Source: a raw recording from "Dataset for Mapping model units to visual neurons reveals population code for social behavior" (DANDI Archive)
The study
The authors ask how lobula columnar (LC) visual neuron types, each converging on one optic glomerulus, encode the sight of a female and guide male Drosophila courtship. They silenced LC types in courting males, modelled the behavior, and imaged calcium in five types (LC6, LC11, LC12, LC15, LC17).

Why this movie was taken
It is one of many imaging sessions collected to record LC responses to visual stimuli; this minute was not chosen for its content. A 4-7-day-old male is head-fixed on an air-supported ball, with a screen on his right showing moving spots and an animated female. The tissue is one type's massed axon terminals in a right-hemisphere optic glomerulus; the type is not named. GCaMP6f brightens with calcium. Left: fluorescence, fixed contrast. Right: smoothed rise above each pixel's 25th percentile in this clip (black 0, white 40 raw units). Single-plane two-photon; 200 frames, about 0.3 s apart, 0-59.7 s, each averaging 15 raw frames, from late in the session. Sideways motion was corrected; depth motion and bleaching were not. Speckle is photon noise. Stimulus times and scale are not recorded; orientation may be rotated or mirrored.

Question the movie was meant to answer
Does calcium in these terminals change during the visual session, and if so when, where and by how much?

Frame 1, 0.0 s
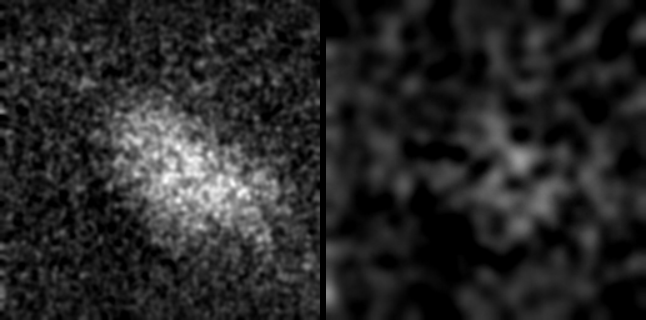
The elongated glow is an optic glomerulus, the neuropil where the axons of a single LC type converge. Each LC neuron spreads dendrites over a small patch of the lobula and so samples a small part of the visual field, then sends its axon to this shared target. In other work, LC types respond to features such as small moving objects or looming, and in most glomeruli retinotopy is largely lost as axons intermingle. A suitable target should depolarize the dendrites, open voltage-gated calcium channels in the terminals and trigger transmitter release onto central neurons that could steer courtship. GCaMP6f reports that presynaptic calcium, summed over many axons, with a rise of about a tenth of a second and a decay of several tenths, so brief events may span only one or two frames here.

The terminals now appear close to their resting level. GCaMP6f makes the whole glomerulus visible against dim surrounding tissue, which reflects indicator density as well as resting calcium. The rise above baseline is weak and patchy, slightly stronger within the glomerulus, but photon noise is also greatest there. Slight residual activity is possible; one frame cannot establish a response or tie it to a stimulus.

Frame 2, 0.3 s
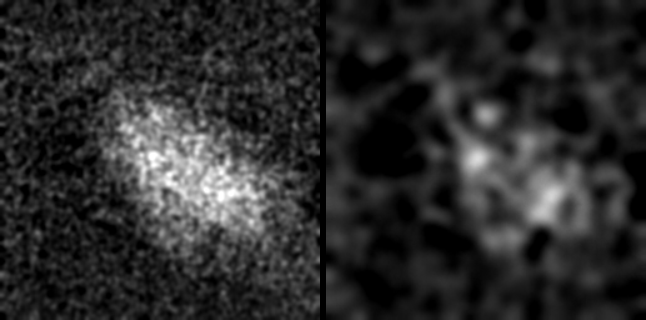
Many LC terminals probably hold raised calcium together at 0.3 s, as would happen if a shared drive had just opened their presynaptic calcium channels. Averaged over the whole glomerulus, GCaMP6f stands about 10 raw units above its usual level, roughly a sixth of the resting signal, and the two halves rise almost equally while surrounding tissue stays near baseline. The terminals were already slightly raised 0.3 s earlier, so the drive may have begun before or at the start of the recording.

Stray light would have lifted the surroundings too. A depth shift should change the outline or the brightness of the axons beyond the tapering end, and neither changes clearly here, so calcium fits better.

The two brightest patches need not be separate groups of active axons. The previous frame's strongest spot lay between them and has not persisted as the peak, so the fine pattern is probably mostly noise; the gain over the glomerulus as a whole is the better evidence. A real response should persist or decay over the next frames, given GCaMP6f's slower decay, whereas noise should reshuffle.

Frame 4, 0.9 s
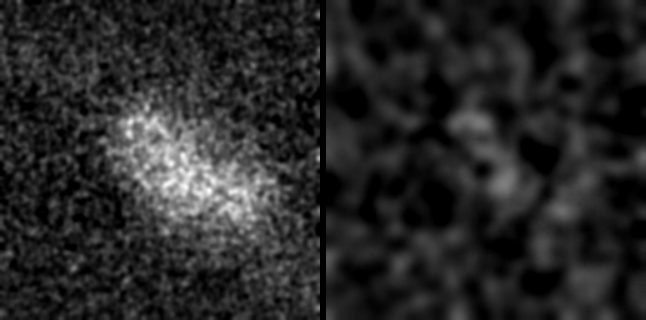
The terminals clear most of the extra calcium by 0.9 s, so the shared drive was brief. Over the whole glomerulus, GCaMP6f stands about 10 raw units above its usual level at 0.3 s, about 8 at 0.6 s and only 2-3 at 0.9 s, with both halves falling together. Two successive frames raised over the same neuropil rule out photon noise as the main cause, and the earlier test of persistence is met.

A fall over a few tenths of a second fits GCaMP6f decay after calcium channels close and the terminals buffer and pump out calcium. The glomerulus keeps nearly the same outline throughout, and the axons beyond its tapering end do not change with it, so a depth shift is a weaker explanation, though not excluded. A brief calcium entry shared by many LC axons is therefore probable; without stimulus times, its trigger is unknown.

One patch toward an end of the glomerulus persisted roughly in place until 0.6 s, while the other bright spots rearranged, so separately active groups of axons remain unproven.

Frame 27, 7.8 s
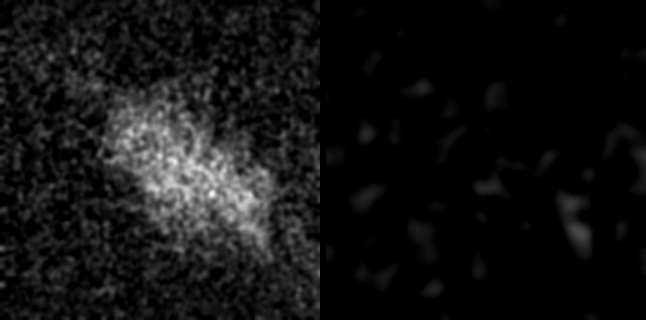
The terminals show no sustained calcium response here. From 0.9 to 6.6 s, GCaMP6f over the glomerulus mostly flickers: a slight gain at 1.5 s has faded by 1.8 s, and patches near the middle at 2.1 and 4.2 s are each gone by the next moment shown, so they are within noise or, at most, brief weak activity.

The change at 7.8 s is probably not neural. Signal drops by about 7 raw units everywhere, and by the same amount in bright terminals, dim terminals and the tissue outside. A fall in LC axon calcium would be largest where the indicator is brightest and could not dim unlabelled surroundings; a depth shift would not subtract the same amount everywhere either. A loss of added background light, for instance from the screen, or a change in the detector's zero level, fits best.

The tapering end looks crisp at this moment, and the only clear local signal lies where thin processes leave it. A slight focus change may add to the dimming there, but the glomerulus otherwise keeps its outline.

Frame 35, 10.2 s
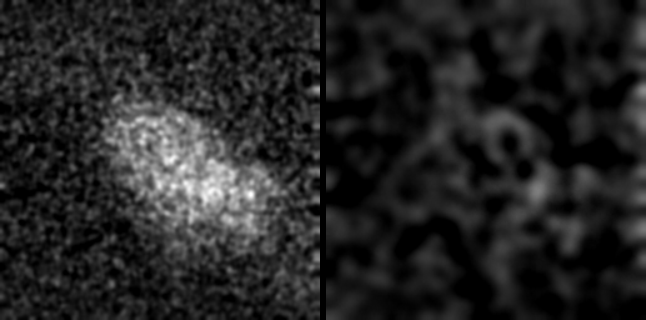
The LC terminals show no clear response here; mostly the light reaching the detector changed. From 8.1 to 9.6 s, the surrounding tissue and glomerulus dim together, abruptly and steadily, while the glomerulus keeps its elongated form. Bright and dim terminals lose nearly the same amount, about 34 raw units, so calcium clearance, bleaching or a depth shift cannot be the cause. A lost additive background fits best, probably screen light switched off between stimuli; the same field-wide step, lasting about 1-2 s, occurs in other flies recorded for this study. A detector offset change is also possible.

Background is mostly back at 9.9 s and fully back by 10.2 s. At 9.9 s GCaMP6f in the glomerulus stands about 5 raw units above what the still-dim surroundings would predict, with the bright terminals gaining most, and by 10.2 s the excess has roughly halved. This could be a small calcium rise in LC axons driven by the screen returning. However, the brain also shifted sideways at 9.9 s, and the excess is little larger than noise, so a neural response is unproven.

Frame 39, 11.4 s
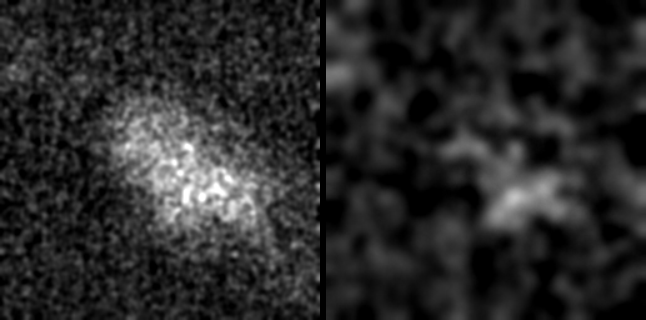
Some LC terminals may be starting a calcium rise, mainly in one half of the glomerulus. From 10.2 to 11.1 s, GCaMP6f patches reshuffle within noise, and the possible response to returning background light does not develop. By 11.4 s, a connected region from the middle of the glomerulus toward the tapering end brightens together, with fine bright clusters. That half gains about 8 raw units, about four times its usual scatter, and the other half about half as much, while surrounding tissue stays near baseline. Returning stray light would not be confined in this way. Calcium entry into a subset of axons would be, with the clusters perhaps being boutons.

The glomerulus keeps its usual length and width, and the axons beyond the tapering end do not brighten with it, which favours calcium over a depth shift. A small patch well outside the glomerulus stays slightly raised from 10.8 s, however, as if other tissue had come into focus, so some movement remains possible. One frame cannot decide; a GCaMP6f-like decay with a stable outline would favour calcium.

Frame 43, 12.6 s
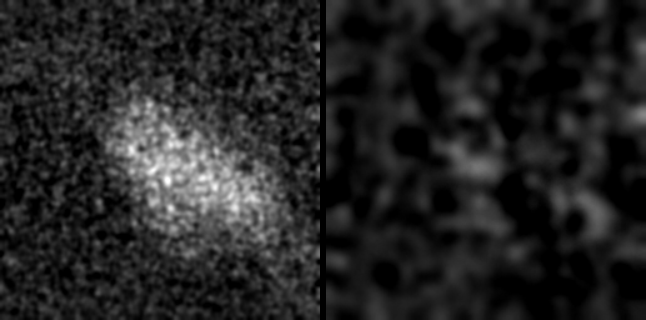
The terminals do not sustain the candidate rise, but its end does not separate calcium from movement. By 11.7 s GCaMP6f over the whole glomerulus has fallen to about a quarter of its gain, and the fine clusters no longer stand out. The half that had brightened keeps rather more, about half its gain, and then fades unevenly to rest by 12.6 s. Calcium extrusion and GCaMP6f decay could leave such a tail, although the remnant is only about twice the frame-to-frame scatter there.

Movement remains an alternative. A patch well outside the glomerulus, where other processes lie, strengthens at 11.7 s and stays raised until about 12.3 s, and the glomerulus looks slightly longer at 11.7 s, as though the brain were shifting a little. This change follows the rise rather than accompanying it, so it explains the 11.4 s brightening poorly. A brief, local calcium transient in some LC axons is therefore possible, but it was small and no sustained response is visible here.

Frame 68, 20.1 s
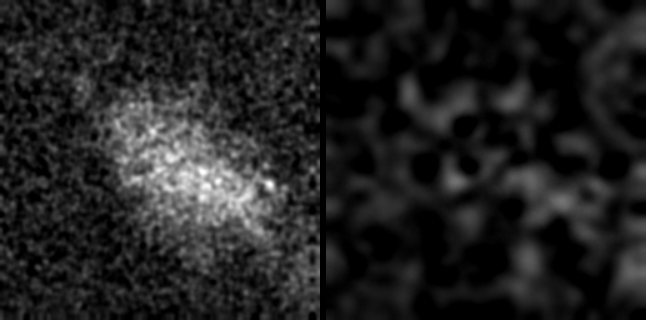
The LC terminals show no strong calcium response over these 7.5 s, though a weak shared rise is possible near the end. GCaMP6f patches change place from one moment to the next until about 18.6 s. From 19.2 to 20.1 s, the glomerulus as a whole stands about 2-4 raw units above its recent level, most at 19.2 and 19.8 s. Each value is only about one to two and a half times the usual scatter, but several in a row hint at low, loosely timed activity across the axons. Spikes or graded depolarizations in a few axons could still be too small or brief to detect.

A weak rise also recurs close to the tapering end at 12.6, 16.2 and 17.7 s and nearby at 20.1 s. A few boutons or incoming axons there could be intermittently active. However, structures at an edge also move easily in and out of focus, and at 20.1 s the brain shifts sideways, the glomerulus looks slightly longer and a bright point appears at its flank. A small movement therefore remains at least as likely as local calcium entry at that moment, and nothing here rises abruptly as a strong shared visual drive might make it do.

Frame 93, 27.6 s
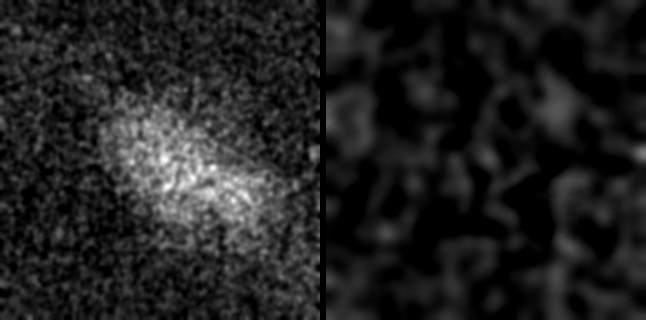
The LC terminals stay near resting calcium, with no shared response that lasts or spreads through the glomerulus. The weak rise toward the tapering end has gone by 21.3 s, when GCaMP6f is at or below baseline over much of the neuropil. The clearest candidate is a compact patch between the middle and that end at 22.5 s, which could be brief calcium entry into a few boutons. It has vanished by 24.0 s, so it may equally be noise where indicator is bright. By 27.6 s, patches outside the glomerulus are as strong as those within it.

The narrower glomerulus at 26.4 s, with bright points along its core but little coherent rise, again suggests a small depth shift. Faint signal near the tapering end at 25.2 s adds little evidence for local activity.

This quiet could mean that no effective target reached these neurons' receptive fields, or that responses had adapted late in the session; without stimulus times, neither can be tested. Events lasting a few tenths of a second could also fall between the moments shown.

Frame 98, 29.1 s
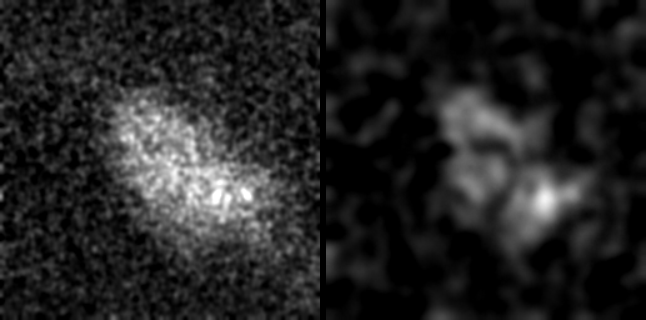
Many LC terminals probably take up calcium together at 29.1 s, in the largest shared rise so far. Until 28.5 s, GCaMP6f only flickers, and a slight gain at 28.8 s is hardly more than noise. By the next 0.3 s average, the glomerulus as a whole stands about 12 raw units, or a fifth of its resting signal, above its usual level. The rise shows as several lobes, with the local peak toward the tapering end, where a few compact spots, perhaps strongly active boutons, stand out. Averaged over each half, however, the rise is nearly equal. Surrounding tissue stays near baseline, so stray light cannot explain this.

The abrupt onset fits near-synchronous opening of presynaptic calcium channels, as when a suitable target drives many LC neurons, but no stimulus time confirms that. The hot spots could mean uneven recruitment of axons or uneven indicator.

Unlike at 11.4 s, the rise includes both halves equally, much as at 0.3 s. The outline and the axons beyond the tapering end stay nearly unchanged, which favours calcium over a depth shift, although the unraised lanes between lobes leave some doubt. A decaying tail over the next frames would support calcium entry.

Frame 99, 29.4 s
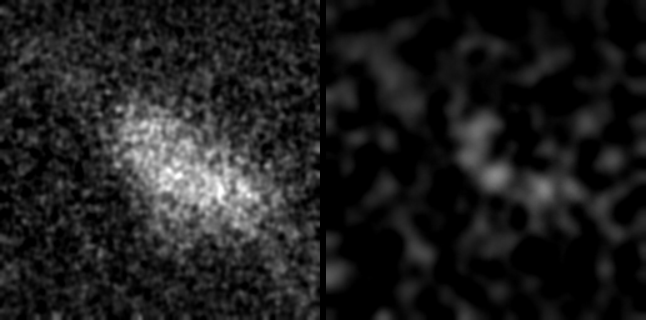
The LC terminals are probably clearing calcium after a brief entry, because the rise falls sharply at 29.4 s but leaves a remnant. Over the whole glomerulus, GCaMP6f keeps a little over a third of its gain. It has dropped to near baseline along both flanks, while a broken band along the core, reaching into both halves, stays raised. Close to the 29.1 s peak, the signal is at about 40% of its earlier strength, roughly what GCaMP6f decay would leave after calcium channels close and the terminals buffer and extrude calcium. Because the remnant spans the glomerulus and stands clear of most of the surrounding flicker, the decay test is largely met.

The decay is not uniform, however. The brightest compact spots have largely faded, the middle patch is at least as strong as before, and part of a previously unraised lane is now raised. Some axons may have been driven slightly later, and photon noise or a small depth shift added to the decay would also redistribute signal this way.

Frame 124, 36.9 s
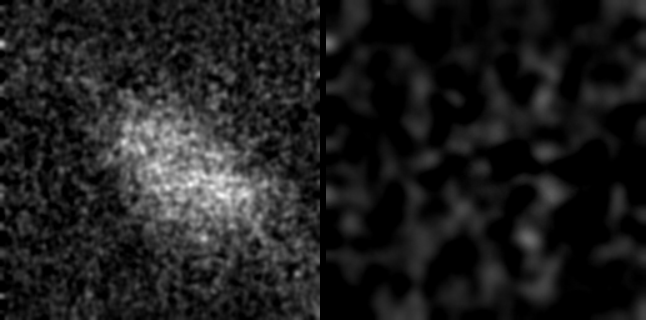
The LC terminals finish clearing the extra calcium and are back at rest by about 30.3 s, where they stay, apart from flicker, through 36.9 s. Over the whole glomerulus, the gain shrinks from about 12 raw units at 29.1 s to 4-5 at 29.4 s, then about 3 and 2 at 29.7 and 30.0 s, and is gone 0.3 s later. That stepwise decline is what calcium extrusion and GCaMP6f decay predict after a short drive to many LC axons, and it argues against prolonged calcium entry or a lasting change of focal plane. A brief depth shift that reversed gradually could mimic it, but the outline stays steady, so calcium is probable though not proven.

Afterwards GCaMP6f shows no second shared rise. The strongest patch at 30.6 s lies beyond the tapering end, outside the main neuropil, and weak spots inside keep changing place. The half away from the taper is slightly raised at 33.6-33.9 s, hardly above noise and without the other half. At 36.9 s faint spots at the tapering end and along one flank are no stronger than flicker, so they are not evidence of renewed activity in those boutons. If a target did drive the population at 29.1 s, nothing comparable follows in this interval.

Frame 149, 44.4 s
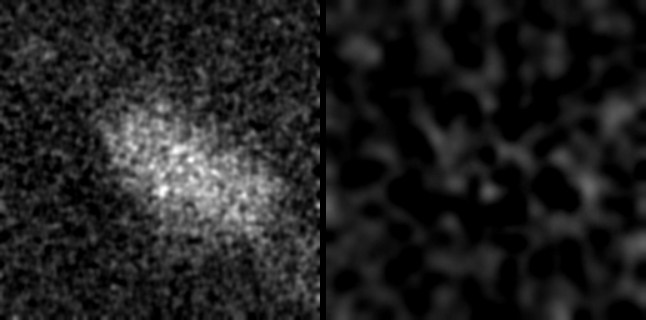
Many LC terminals probably take up calcium again at 41.4 s, in a smaller version of the 29.1 s rise. The population stays near rest before this, and the isolated patches at 38.1 and 40.8 s each fail to persist. At 41.4 s GCaMP6f then rises by about 7 raw units over the whole glomerulus, some four times the usual scatter and about an eighth of the resting signal. Both halves take part almost equally and surrounding tissue does not brighten, as expected if a shared but weaker drive reached many axons.

The gain halves by 41.7 s and halves again by 42.0 s, when what remains is a connected band along the core from the middle toward the tapering end. By 42.3 s the glomerulus as a whole is at rest. This graded fall fits calcium extrusion and GCaMP6f decay, and the outline stays steady at the peak. A faint extension beyond the tapering end at 40.8 and 41.7-42.0 s suggests that the focal plane may also have moved slightly, but it does not brighten with the rise at 41.4 s.

Faint patches remain near the band's far end at 42.6-43.2 s, and by 44.4 s the signal is scattered, as strong outside the glomerulus as within.

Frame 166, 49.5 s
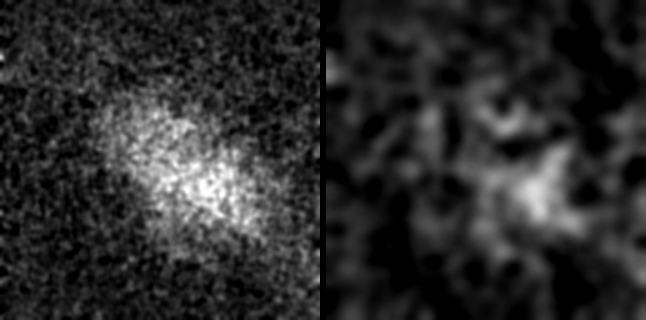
Some LC terminals probably take up calcium at 49.5 s, the largest rise since 29.1 s, but more in one half of the population's neuropil. Until 48.3 s, GCaMP6f only flickers. At 48.6-49.2 s the whole glomerulus is slightly raised, by about 2-4 raw units in both halves. By 49.5 s a connected, much brighter region lies in the half toward the tapering end, which gains about 13 raw units, with a weaker lobe along one flank. The opposite half gains about 6, less than half as much. Fainter haze outside the glomerulus suggests a little added background, but that cannot produce so concentrated a peak. If the earlier gain was part of the event, recruitment built over about a second.

The peak again lies between the middle and the tapering end, as at 29.1 s, although that rise was shared equally by both halves. Axons there may be recruited more readily here; it need not map a position in visual space.

The brain also shifts in the same frame. The glomerulus looks broader and extends farther toward the tapering end, and the axons beyond that end brighten too, so new terminals coming into focus could contribute. A decaying tail with a stable outline would favour calcium.

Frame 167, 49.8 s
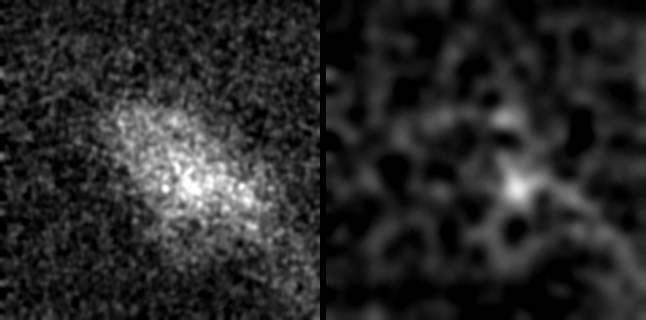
The terminals keep a raised patch for a second frame, but it does not decay simply in place, so calcium and brain movement probably both contribute. GCaMP6f falls over most of the half that brightened at 49.5 s, and the small lobe on the flank fades roughly where it was, as expected once channels close and calcium is cleared. The strongest rise, however, is now a compact spot nearer the middle, about as bright as the earlier peak. Decay alone cannot shift a peak; either other boutons took up calcium slightly later, or a depth change brought different terminals into focus.

Several sharp spots and a thin raised strand running along one edge and past the tapering end favour a contribution from depth change, perhaps with axons coming into focus there. The outline was therefore not stable, and the 49.5 s test is only partly met. I now rate calcium entry there as possible rather than probable, and weaker evidence than the 29.1 s event.

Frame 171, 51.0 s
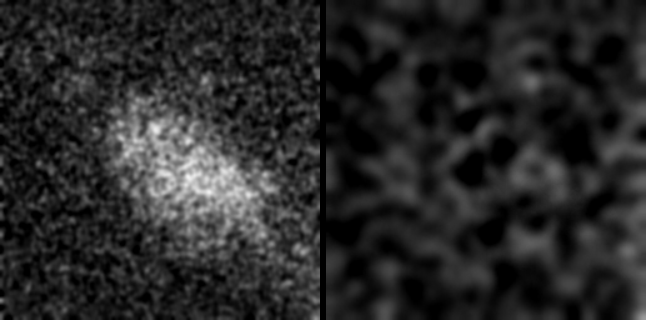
The LC terminals return to rest by 50.4 s, and the compact spot near the middle of the glomerulus now decays the way calcium clearance predicts. GCaMP6f there falls to roughly half its 49.8 s strength by 50.1 s, in nearly the same place, and no coherent remnant is left one frame later. A lone bright point nearby at 50.7 s does not persist and is no stronger than flicker, so boutons there show no second calcium entry.

The axons beyond the tapering end behave differently: the signal there is strongest at 50.1 s and remains somewhat raised through 51.0 s, after the central rise has gone. The glomerulus also stays displaced toward that end over the same time, most at 50.4 s. Axons running into the glomerulus have therefore probably come into better focus, although they may themselves carry calcium.

The displaced view outlasts the central rise, and at 50.4 s it exists without any brightening of the glomerulus. That change of view alone therefore does not make the terminals brighter. This strengthens the case for a brief local calcium response at 49.5-50.1 s, though a different or uneven brain movement in those frames could still contribute.

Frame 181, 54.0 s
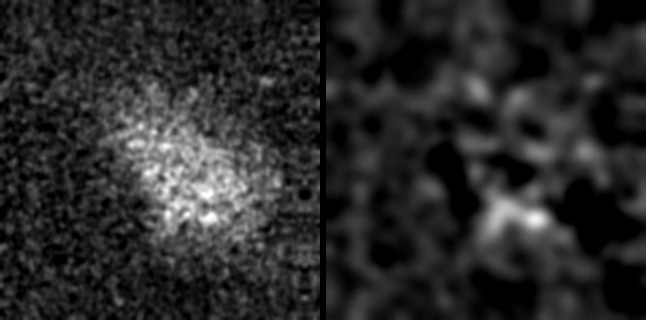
The brain moves from about 53.4 s and most strongly at 54.0 s, so the strong local rise on one flank of the glomerulus is weak evidence for calcium entry. The LC terminals stay near rest until 53.1 s, with only rearranging flicker. At 53.4 s a faint patch between the middle and the tapering end barely exceeds flicker, and by 53.7 s it is stronger while the axons beyond the tapering end have dimmed. By 54.0 s GCaMP6f rises in a compact region along the nearby flank, with sharp, bouton-like spots, while the tapering end falls below baseline and the glomerulus becomes shorter and broader. Averaged over the whole glomerulus there is almost no gain. Calcium entry would brighten active axons without removing signal from neighbours that were already at rest; a tilt or depth shift would do both. Mirrored speckle at the image border, already widening at 53.4 s, shows that motion correction also made a large sideways shift.

Some boutons could still be active, since a male that moves may also be seeing a target. A local remnant that decays after the outline recovers would support that.

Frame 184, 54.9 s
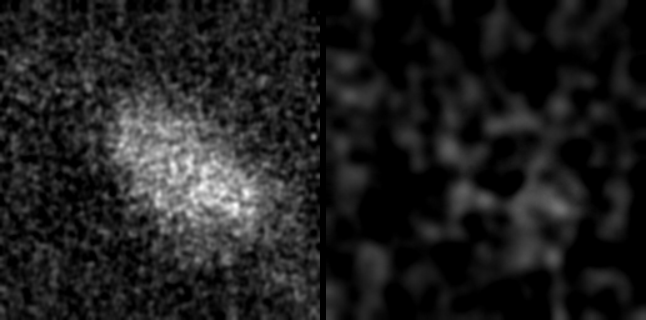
The brain probably settles back over this interval, and the LC terminals return to near rest with no calcium response that outlasts the movement. The flank rise falls to roughly half by 54.3 s in nearly the same place, is diffuse at 54.6 s, and leaves only faint signal, little above flicker, by 54.9 s. Calcium extrusion and GCaMP6f decay could produce that graded fall.

However, the glomerulus recovers its elongated outline over the same 0.9 s. The tapering end stays below baseline at 54.3 s, when the flank is still raised, and has largely recovered by 54.9 s, while the mirrored speckle at the border shrinks away. Tissue slipping out of and back into the focal plane links these changes; decay in active boutons alone would not restore the neighbouring end. Surrounding haze also drops at 54.3 s, so a little added background probably inflated the 54.0 s rise.

The test for a remnant after the outline recovers is therefore not met, although brief calcium entry during the movement cannot be excluded.

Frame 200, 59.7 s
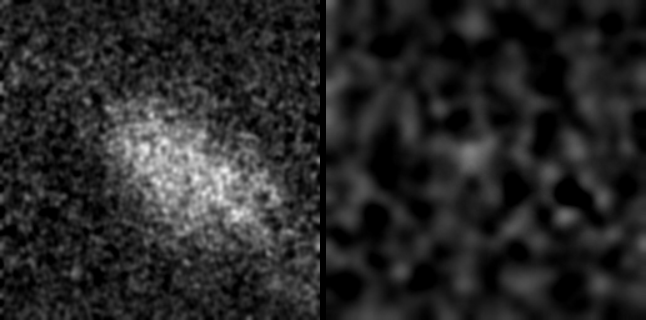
The LC terminals finish the minute near resting calcium, with no response that lasts through the glomerulus. At 55.2 s GCaMP6f is briefly raised by about 4 raw units across both halves, with a steady outline. This could be a weak shared calcium entry, but it is only about twice the usual scatter and leaves no tail by 55.5 s. Small patches at 55.8 and 56.4 s do not hold their place.

At 57.0 s a stronger rise from the middle toward one flank could be calcium entry into some axons. However, the tissue beyond the tapering end falls below baseline in the same frame, the glomerulus looks shorter and broader, and the image was shifted sideways again, a weaker version of the pattern at 54.0 s. Brain movement is the likelier cause, and it is still settling at 57.3-57.6 s. By 58.2 s only weak, scattered signal remains. The slight patches at 59.7 s are no stronger inside the neuropil than flicker.

Across the minute, the shared rises at 0.3, 29.1 and 41.4 s are the probable population responses, each over within about 1.2 s and nearly equal in the two halves. Without stimulus times, they cannot be called visual, nor can the quiet be called a failure to respond.

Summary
LC neurons each sample a small part of the visual field through dendrites in the lobula, and one type's axons converge in this glomerulus. Effective targets should open calcium channels in the terminals and drive transmitter release onto central neurons; GCaMP6f reports that calcium. For most of the minute the terminals stayed near rest, with only flicker. Three brief rises were shared by the whole glomerulus: at 0.3 s, gone by about 1.2 s; at 29.1 s, the largest, decaying stepwise until 30.0 s; and at 41.4 s, gone by 42.3 s. In each, both halves rose nearly equally with a steady outline, so brief calcium entry into many axons is probable. Background fell equally across glomerulus and surroundings from 7.8 to 9.6 s, probably because screen light was lost. Rises mainly in the half toward the tapering end, at 11.4 s and more strongly at 49.5-50.1 s, are possible local calcium events; the second overlaps a brain shift. Brain movement best explains 53.4-54.9 s and probably 57.0 s. The terminals ended near rest.

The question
The movie answers partly. Calcium probably rose across many terminals at 0.3, 29.1 and 41.4 s, by about 10, 12 and 7 raw units averaged over the glomerulus, or roughly a sixth, a fifth and an eighth of its resting signal above the surroundings. Each rise was back near baseline within about 1.2 s. At 29.1 s the local peak, between the middle and tapering end, approached the 40-raw-unit display limit, with other lobes at about half to two-thirds of that. These rises are small: in recordings from five other flies in the same study, the largest rises reach about 30-60%. The best evidence is the spatially shared onset and graded decay, against steady surroundings. The 49.5-50.1 s rise is as large but weaker evidence because different terminals came into view; 11.4 s is smaller, and 54.0 s is mostly movement. Uncorrected depth motion prevents certainty or a calibrated calcium change. Without stimulus times, no rise can be called visual.

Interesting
1. Some rises are shared equally by both halves (0.3, 29.1, 41.4 s), while those at 11.4 and 49.5 s favour the half toward the tapering end. Different stimuli may recruit all axons or only some. I am confident of the difference in pattern, but have low confidence that the local rises reflect calcium alone. Volumetric imaging with a calcium-insensitive red marker, while mapping receptive fields, would test this.

2. The rises at 49.5, 54.0 and 57.0 s coincide with changes in the glomerulus outline, whereas the three shared rises do not. Artifact is likeliest for 54.0 and 57.0 s, but walking or courtship state could also modulate LC terminals. My confidence in such modulation is low. Ball tracking with the red marker, in darkness and with stimuli, would separate these.

3. A thin strand past the tapering end brightens at 49.8 s and stays raised until 51.0 s, after the central rise. Faint strands lie there when the whole minute is averaged, so this is probably the bundle of LC axons, moving into better focus. I am confident of the strand and moderately confident of its identity. Sparse labelling and faster imaging could show whether axon signals precede bouton signals.

